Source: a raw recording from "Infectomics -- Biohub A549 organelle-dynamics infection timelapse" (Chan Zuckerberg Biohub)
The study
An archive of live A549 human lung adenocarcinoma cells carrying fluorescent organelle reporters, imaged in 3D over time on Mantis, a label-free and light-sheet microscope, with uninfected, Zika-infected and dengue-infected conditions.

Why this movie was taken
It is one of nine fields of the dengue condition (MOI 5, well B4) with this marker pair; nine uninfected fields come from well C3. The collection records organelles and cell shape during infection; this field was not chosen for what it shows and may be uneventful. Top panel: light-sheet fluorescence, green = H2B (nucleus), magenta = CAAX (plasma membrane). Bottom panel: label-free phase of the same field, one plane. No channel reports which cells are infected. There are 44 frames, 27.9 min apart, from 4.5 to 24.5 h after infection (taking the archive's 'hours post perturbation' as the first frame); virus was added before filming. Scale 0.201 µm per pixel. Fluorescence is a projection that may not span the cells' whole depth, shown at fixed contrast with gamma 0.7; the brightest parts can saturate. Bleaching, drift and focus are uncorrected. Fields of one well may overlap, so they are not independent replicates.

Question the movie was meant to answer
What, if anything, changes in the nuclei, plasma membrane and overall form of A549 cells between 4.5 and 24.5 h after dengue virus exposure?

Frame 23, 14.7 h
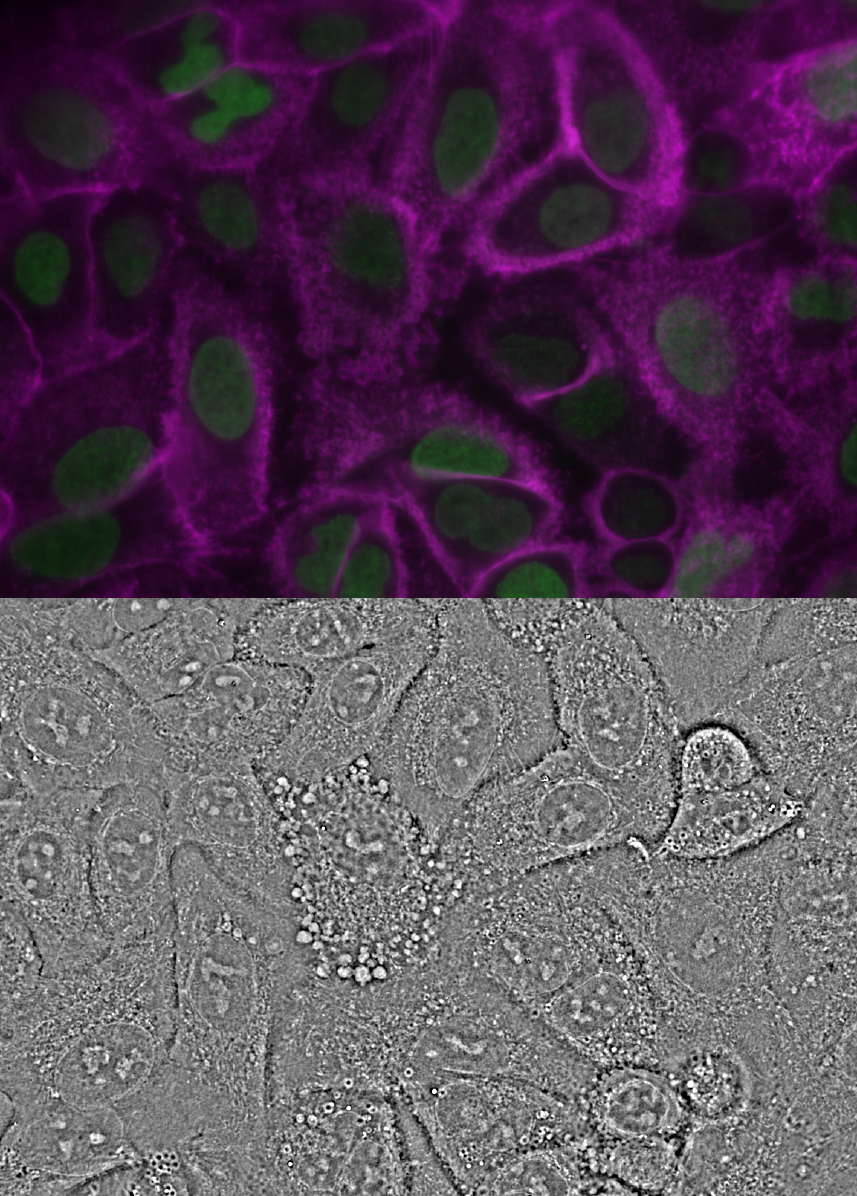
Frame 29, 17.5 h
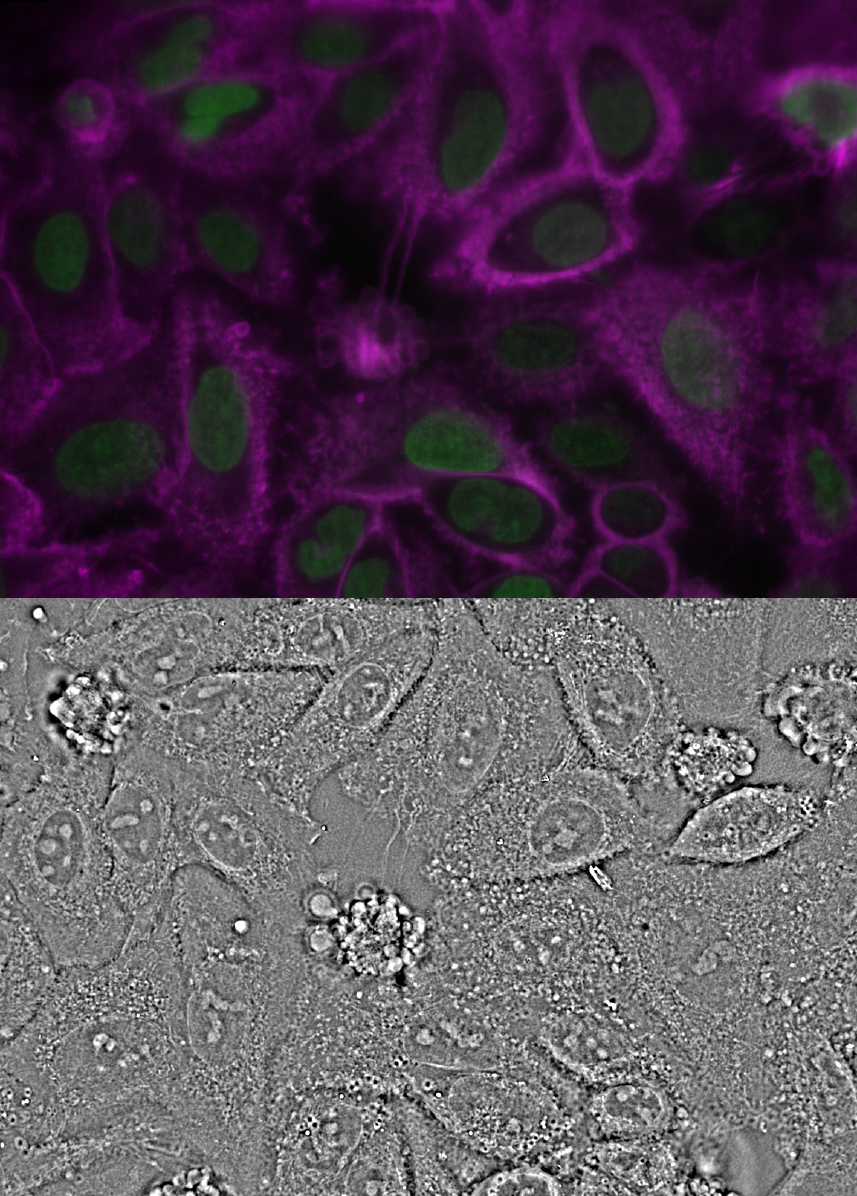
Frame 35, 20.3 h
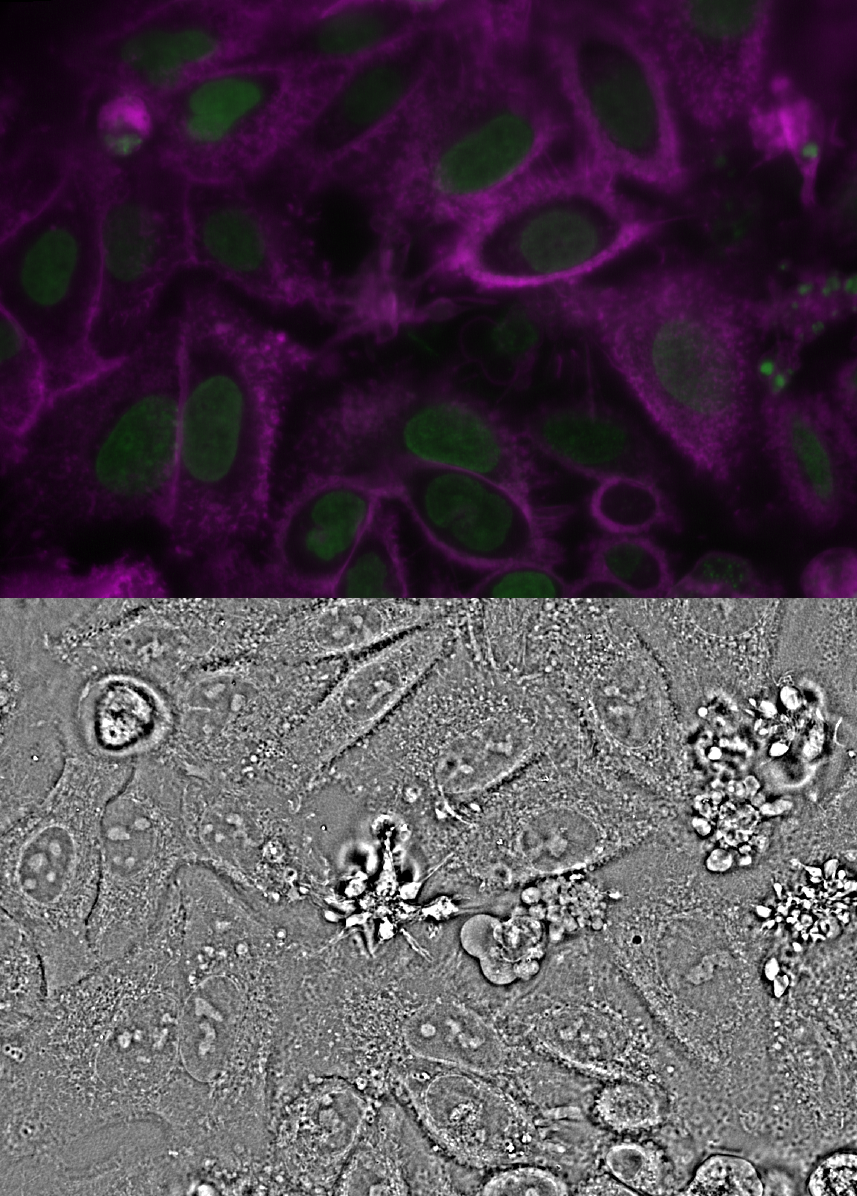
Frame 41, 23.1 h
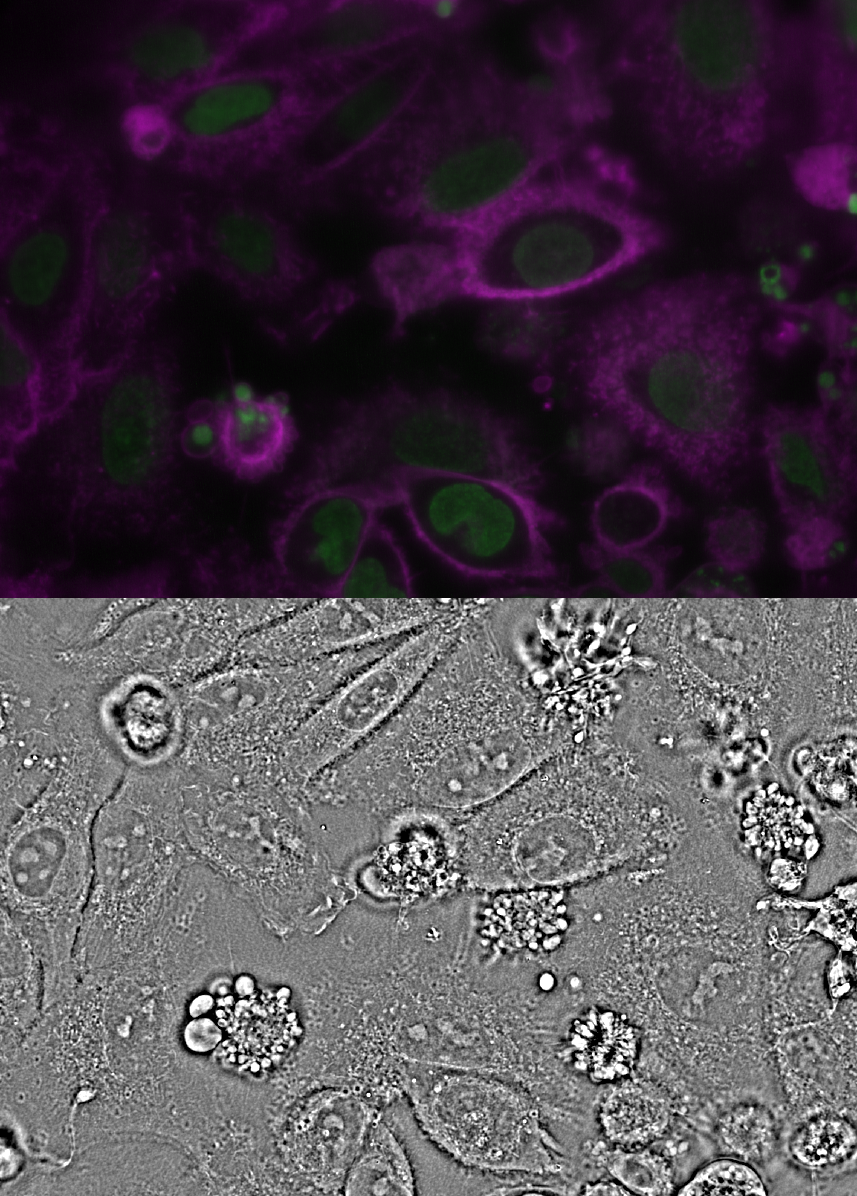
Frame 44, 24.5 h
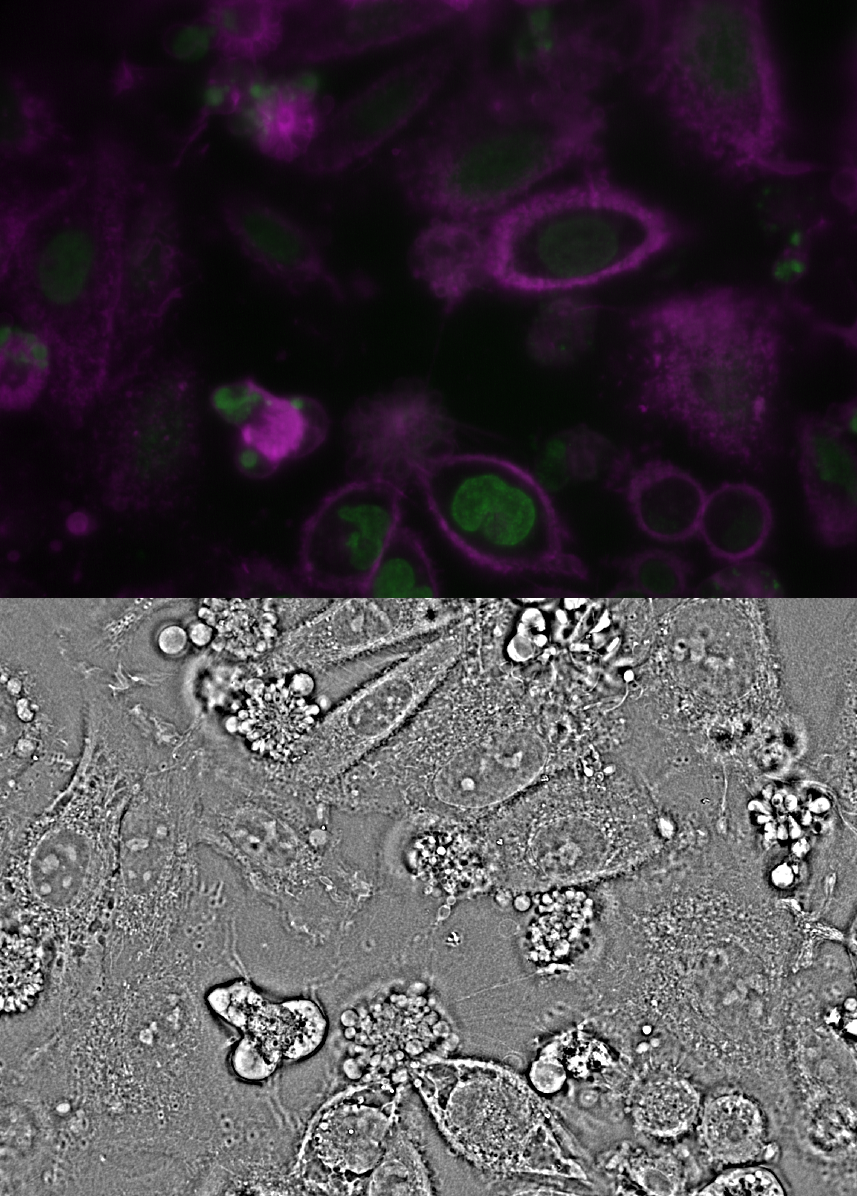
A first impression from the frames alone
Survivors do not move into the space left by dying neighbours. Seen: when the upper-middle cell collapses (frame 28), CAAX-poor bare substrate opens. It stays open and joins other gaps through frame 44. No flanking cell sends a clear lamella into it, and no ring of neighbours closes under the corpse. Earlier in this movie the central cell pushed an edge out by about 11 µm in an hour (notes), so this sheet could protrude. Established: healthy epithelia usually close over an apoptotic cell by neighbour protrusion and actomyosin contraction. Inference: flat, nucleolated survivors may already have lost motility or contact signalling, which would be an earlier and wider change than death. The signal is the lack of a repair response, not the deaths themselves.

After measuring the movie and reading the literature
Two neighbours edge into a dead cell's space
In one dengue-exposed field, two of four cells beside one dead cell slowly extended edges into the empty space without closing it, so a total loss of this response is ruled out there, but whether it is slower than in uninfected cells could not be tested.

The decisive test, edge advance into matched death-made gaps in uninfected cells, could not be run: none was found in two uninfected movies. What follows rests on one death in one field.

A cell in the upper middle of this dengue-exposed sheet collapses between frames 27 and 28, leaving smooth bare substrate. The first reader saw the space stay dark in the membrane channel and inferred that survivors had lost motility. The gap is real and partly bare at frame 44. The claimed absence of any response is not.

The membrane projection could have produced that impression. Its median halves between frames 29 and 44, so a fixed dark threshold makes the gap appear to grow, and thin edges are missed. In phase, two of four flanking cells protrude. The upper cell's edge advances 6.7 µm between frames 30 and 43, of which 4.1 µm is drift-controlled. The left cell has a ruffled lamella below it by frames 40-43. Against this, a second line on the upper edge is flat until frame 40, the left cell's edge facing the upper gap does not advance to frame 41, and the right and lower cells were not quantified. Gap area falls from 497 to 137 µm² by frame 36, exaggerated by the corpse, then stalls.

Persistent gaps are not exclusive to dengue. One uninfected gap shrinks from 1556 to 368 µm² and remains open after 18.6 h; another opens and enlarges late. But two other uninfected gaps close, and late gaps in dengue other3 shrink more slowly than the uninfected one. Early in dengue other4, a 2439 µm² gap nearly closed. Late nuclear speeds overlap between conditions, falling over time in both. Late net displacement in the main movie drops from median 3.3 to 2.0 µm, and its 90th percentile, 3.8 µm, is below both controls (6.8, 13.0).

The best explanation, inferred, is slow A549 spreading around an attached corpse, outpaced by deaths. Complete motility loss is contradicted for this event; a moderate slowing is open. Its cause, the survivors' infection status, and the roles of the corpse and light are untested, with one well per condition. Fast sealing as a norm comes from dense MDCK.

The nearest paper opened shows RSV slowing airway-cell scratch repair; rhinovirus does similarly. I found no dengue equivalent, and these data do not establish one. The record has no paper.

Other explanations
(a) Complete loss of motility or contact signalling in flat survivors (first reader): about 0.05. Needs infection status, F-actin or signalling and a matched control; none available. Against: 2 of 4 flanking cells protrude; late nuclear speeds overlap.
(b) Partial late slowing in dengue-exposed cells: about 0.2. For: stall after frame 36; slow late closure of both other3 gaps; 90th percentile late net displacement 3.8, 5.3, 6.5, 8.6 µm in dengue against 6.8, 13.0 uninfected; main median 3.3 to 2.0 µm. Against: medians overlap (1.9-2.3 against 1.8-3.5, so dengue is at the low end); main upper edge about 1.1 µm/h; few, overlapping tracks, one well per condition.
(c) Display only, gap actually covered: under 0.03; smooth substrate is visible in phase.
(d) Corpse and retraction fibres block entry: plausible contributor, untested.
(e) Light dose or culture ageing: plausible contributor, untested; nuclear speed also falls in both uninfected movies.

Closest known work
Nearest opened: PMC8321853 (passages): RSV slows scratch closure in 16HBE and primary airway cells after 48 h infection, via RhoA-ROCK and stress fibres. Same idea (virus impairs restitution); differs in virus, cells, time, and scratch not death; it has proper controls, and notes A549 work with accelerated motility.
PMC1283981 (passages): rhinovirus reduces repopulation of BEAS-2B wounds at 24-72 h, attributed to reduced proliferation.
PMC7810754 (passages): in dense MDCK, neighbours send basal lamellipodia under apoptotic cells, sealing in about 30 min. It is the norm the first reader assumed, in a denser epithelium.
PMC4510701 (abstract only): gap geometry controls crawling and cable closure.
PMC2930870 (abstract only): dengue and Rac1/actin in ECV304.
PMC5142808 (abstract only): RSV, ARP2 and filopodia in A549.
Left as new: nothing established. Dengue-impaired gap closure was not found in title/abstract searches, and these data do not show it.

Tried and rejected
Whole-field bare area by phase texture: over-counts thin cytoplasm, especially early; gap windows in a check share this mask and may clip gaps, so their areas and the radius arithmetic are approximate. Fixed-threshold CAAX-dark area: confounded by dimming. Edge lines at frame 28 (retraction fibres) and late, when gaps merge, jump. Automated speck finding fails after frame 38. Nuclear tracking: incomplete late because nuclei dim; overlapping windows and shared wells, so no significance test. Not run: matched uninfected death-made gaps, infection staining, F-actin.

